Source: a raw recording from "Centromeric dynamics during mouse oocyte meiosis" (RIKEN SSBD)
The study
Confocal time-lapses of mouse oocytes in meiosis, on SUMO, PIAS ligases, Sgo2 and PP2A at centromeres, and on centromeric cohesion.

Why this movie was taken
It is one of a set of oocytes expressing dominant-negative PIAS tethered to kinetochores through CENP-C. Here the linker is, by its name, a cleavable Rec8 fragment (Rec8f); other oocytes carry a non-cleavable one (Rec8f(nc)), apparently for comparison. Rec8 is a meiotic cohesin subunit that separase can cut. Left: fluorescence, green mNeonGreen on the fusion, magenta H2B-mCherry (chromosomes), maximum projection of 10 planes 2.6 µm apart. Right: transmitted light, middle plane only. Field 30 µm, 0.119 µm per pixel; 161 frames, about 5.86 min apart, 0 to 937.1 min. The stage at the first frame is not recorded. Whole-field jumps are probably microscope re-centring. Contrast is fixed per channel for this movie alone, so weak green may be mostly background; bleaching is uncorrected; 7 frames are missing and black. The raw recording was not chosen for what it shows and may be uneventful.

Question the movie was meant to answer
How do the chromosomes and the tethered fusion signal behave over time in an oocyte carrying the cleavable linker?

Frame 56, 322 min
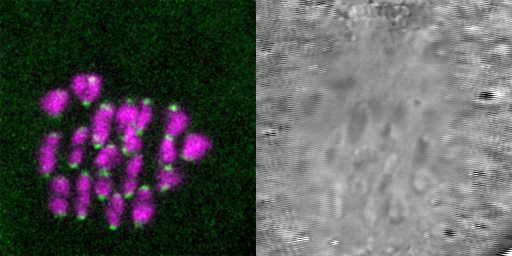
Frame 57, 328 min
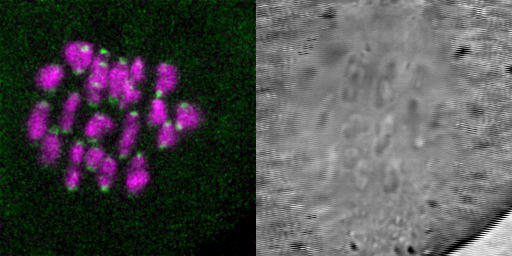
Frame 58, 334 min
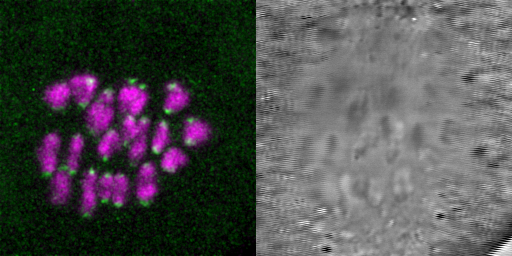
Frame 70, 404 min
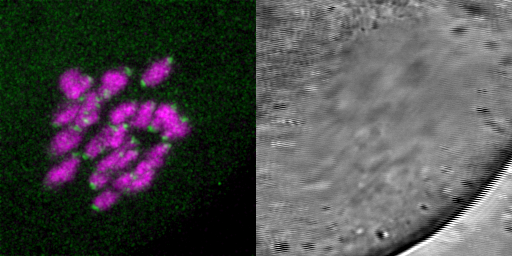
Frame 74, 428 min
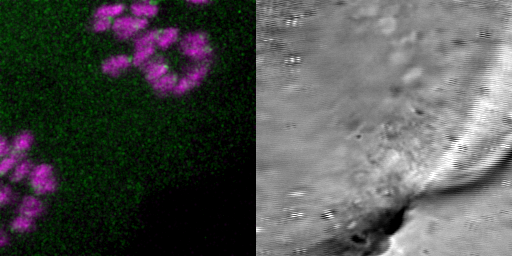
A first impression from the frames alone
The kinetochore fusion drops stepwise as homologues part, but not completely. Fusion foci fade slowly through prometaphase I. They then fall to less than half their remaining contrast between 416 and 433 min, as homologues separate. They do not recover while H2B-mCherry brightens in the packed set. A step locked to chiasma release is what separase cutting the Rec8 linker predicts, if mNeonGreen lies on the PIAS side. The remaining foci are also interesting. They could be uncut tether protected at centromeres by Sgo2-PP2A, as native Rec8 is, or simply excess fusion. Supporting comparison with non-cleavable oocytes comes from few recordings.

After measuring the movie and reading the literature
Cuttable kinetochore tag dims slightly at first anaphase
When paired chromosomes separate, a fluorescent tag on a cuttable kinetochore linker ended slightly dimmer, relative to the DNA label, in three of three mouse eggs and not in three of three with an uncuttable linker, but much of the sudden drop seen by eye occurs with both linkers.

What could not be tested comes first. No movie here blocks separase or Sgo2 or labels the CENP-C side, so cutting is inferred, never seen. The test that could be run, non-cleavable oocytes, went against the raw claim: their foci also lose peak contrast at anaphase, 3 of 3, overlapping the cleavable ones.

In L32 the step is visible. Focus contrast roughly halves between frame 72 and frames 75-76, as homologues part (frame 71 is black), and faint foci persist. The slow fade before it occurs in 6 of 6 oocytes. H2B per area drops to 0.70-0.83 of its trend at the same moment in 6 of 6, so a large share of the step is not about the linker. Maximum projection of planes 2.6 µm apart could produce such a share as foci move between planes.

A smaller construct-linked part remains. Small-structure green per H2B, against each oocyte's own trend, is 0.88, 0.77 and 0.72 in 3 of 3 cleavable and 1.01, 1.11 and 1.24 in 3 of 3 non-cleavable oocytes, under five settings. Without the H2B denominator the groups still separate. But three against three gives p = 0.05 one-sided at best, the measure was chosen after peak contrast failed to separate, and most anaphase frames are cut by the field edge. With whole sets only, L32 is 0.94, inside its mock range of 0.93-1.07, L48 has no frame, and one like-for-like measure ties L52 with non-cleavable L6. For the oocyte in which it was proposed, the corrected step is therefore borderline.

Later, the non-cleavable fusion doubles or more per H2B on packed telophase chromosomes in 3 of 3 oocytes; the only cleavable oocyte in view, L48, stays at 0.83. Most of that rise is diffuse, so compaction may contribute. L32 and L52 leave the field, and 'does not recover' is untested for L32.

I infer, at about 70%, that separase cuts part of the tether in these cleavable oocytes, on top of an optical drop. The uncut fraction cannot be measured, because diffuse and bleed-through green set a floor. Protection of the residue by Sgo2-PP2A is untested.

The nearest known work I opened is PMC12017502: Rec8 and Scc1 sensors lose their released fluorophore from mouse oocyte chromosomes around anaphase I. What differs is only the kinetochore placement, and that is the premise of the source's own Figure 4, very probably Ding et al. 2018, which I could not read. The result is expected; raw focus intensity overstates it.

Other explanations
Depth, motion and crowding alone (about 20%): H2B dims in 6 of 6 and non-cleavable foci drop too; does not readily explain the corrected ordering. Oocyte, date, expression or field-cut differences between small groups (about 10%): L48 is dimmer, L52 is from another day, most frames are edge-cut; not excluded. Bleaching or dilution: explains the fade shared by 6 of 6, not the difference between constructs. Residual foci: excess or incompletely cut fusion, newly made fusion after separase is re-inhibited, Sgo2-PP2A protection, or bleed-through/diffuse chromatin green; not separable here, and Sgo2 protection is untested in all 6 movies.

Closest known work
Nearest: PMC12017502 (opened), H2B-mScarlet-hRec8-mNeonGreen and H2B-mCherry-hScc1-eGFP sensors in mouse oocytes; cutting sends the green part off chromosomes around anaphase I, with a two-colour ratio and the same timing for Rec8 and Scc1. Left as new here: only the placement at kinetochores through CENP-C, probably already in the source paper. PMC12436617 (opened): chromosome-targeted Scc1 sensor in oocytes. PMC9656630 (opened): review of such sensors, including Rec8. PMC8629431 (opened): endogenous centromeric REC8 cleaved in meiosis I, not a tether. PMC8013787 (opened): no match to the search words.

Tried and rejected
Fixed top-20 foci: biased when one set leaves the field; number scaled to H2B instead. Peak focus contrast, raw or per H2B: does not separate the constructs. Integrated green/H2B: separates early (0.83, 0.43, 0.83 v 1.19, 1.31, 1.07) but with another ring background L32 and L52 at +2..3 reach 1.08 and 1.05, against L7 1.04, so not robust. Saturation: at most 2 green pixels by f56-76. Late MII levels: inconsistent between oocytes. Telophase of L32 and L52: out of field. Projection: a maximum over 2.6 µm planes can miss small foci between planes and merge crowded ones, so it could make part of the raw step and the telophase rise; smoothing, clipped black and per-movie contrast add to this. L29 and mut_L1 not opened (limit of five).

